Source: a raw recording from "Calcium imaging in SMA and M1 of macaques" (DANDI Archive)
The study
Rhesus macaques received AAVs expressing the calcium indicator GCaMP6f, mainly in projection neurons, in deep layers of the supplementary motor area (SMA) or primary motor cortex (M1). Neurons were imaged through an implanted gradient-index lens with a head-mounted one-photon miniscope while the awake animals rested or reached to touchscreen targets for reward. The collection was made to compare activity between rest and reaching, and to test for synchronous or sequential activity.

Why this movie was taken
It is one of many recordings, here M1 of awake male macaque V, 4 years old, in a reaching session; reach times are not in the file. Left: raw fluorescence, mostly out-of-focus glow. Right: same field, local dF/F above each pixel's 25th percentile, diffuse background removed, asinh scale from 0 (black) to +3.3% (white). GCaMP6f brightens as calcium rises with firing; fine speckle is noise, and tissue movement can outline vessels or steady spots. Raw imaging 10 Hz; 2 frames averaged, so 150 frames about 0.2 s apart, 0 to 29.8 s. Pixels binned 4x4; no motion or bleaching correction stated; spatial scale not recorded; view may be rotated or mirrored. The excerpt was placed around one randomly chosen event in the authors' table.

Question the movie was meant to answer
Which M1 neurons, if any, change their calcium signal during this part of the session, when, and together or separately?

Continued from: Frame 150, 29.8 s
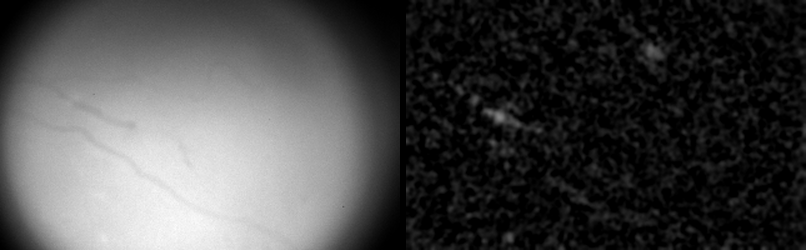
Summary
Projection neurons deep in M1 admit calcium when they spike, brightening GCaMP6f, and dim as pumps and buffers remove it. Most of the field stayed near baseline. A neuron beyond the lower vessel fired at 0.4 s and again from about 8.2 to 15 s, too long for a single burst. The upper-vessel-edge neuron burst at 8.2 s, just as that cell resumed, then at 13.4 s and near 23 s. A neuron beyond the central vessel fired briefly at 9.4, 13.0 and 14.0 s, the first time together with a small cell beyond the lower vessel. The neuron well past the upper vessel was most active from 19.0 s, peaking near 19.4 s with a second rise near 20.6 s. From about 22.8 s that cell, the edge neuron and a far neuron fired together. The first faded by 24.8 s, the other two near 28.4 s. A previously silent neuron, far beyond the central vessel, lit up from 28.8 s.

Vessel outlines have two probable causes: brief sideways shifts of the tissue, clearest at 15.8 s, and spells of a second or more (near 3–4.6 and 26–27 s) when part of the lower vessel absorbed less light without staying displaced.

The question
Partly answered. Seven neurons changed convincingly or very probably: the sustained cell (0.4–2.4 s and 8.2–15 s; see 10.0 s), the edge cell (8.2–11 s, 13.4–15.6 s and 22.8–28.4 s; see 24.8 s), the cell beyond the central vessel and its small partner (see 10.0 s), the cell past the upper vessel (19.0–21.4 s and 22.6–24.8 s), the far cell (22.6–28.4 s; see 24.8 s) and the late cell (28.8–29.8 s). Weaker ones, including the cell of 7.2 s, a focus beside the upper vessel and a neighbour at 12.2 s, are only probable. Activity was mostly separate or loosely overlapping, with pairs at 8.2 and 9.4 s, a tentative pair at 16.4 s and one strong three-cell episode near 23 s. No repeated sequence appeared. Movement, noise and 0.2 s sampling limit detection and timing, and without reach times nothing can be tied to behaviour.

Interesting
1. Signals lasted from under a second to more than six. The 9.4 s pair halved in about 0.4–0.7 s, while the edge and far cells took roughly 1.5–2 s, so the slow falls are not simply the indicator's limit. Some cells may receive sustained drive, or clear calcium slowly. I am confident the durations differ, unsure why. Recording spikes alongside GCaMP6f would separate prolonged firing from slow clearance.

2. Partners changed between bursts. The edge cell started with the sustained neuron at 8.2 s but with the far cell and the cell past the upper vessel near 23 s, and that last cell fired without either near 20 s. The cell beyond the central vessel had a partner at 9.4 s but not at 13.0 s. Shared input may recruit shifting groups, or the overlaps were chance. Confidence in coupling is low. Motion-corrected traces across many sessions, compared with time-shifted controls, would test it.

3. Tissue shifts accompanied some onsets (7.2 and 16.4 s), but the large 15.8 s shift brought no convincing new burst. The animal's movements could both displace the cortex and engage M1, though displacement may also mimic weak firing. Confidence is low. A head accelerometer, video, muscle recordings and touchscreen times, with a calcium-insensitive reference fluorophore, would separate these.

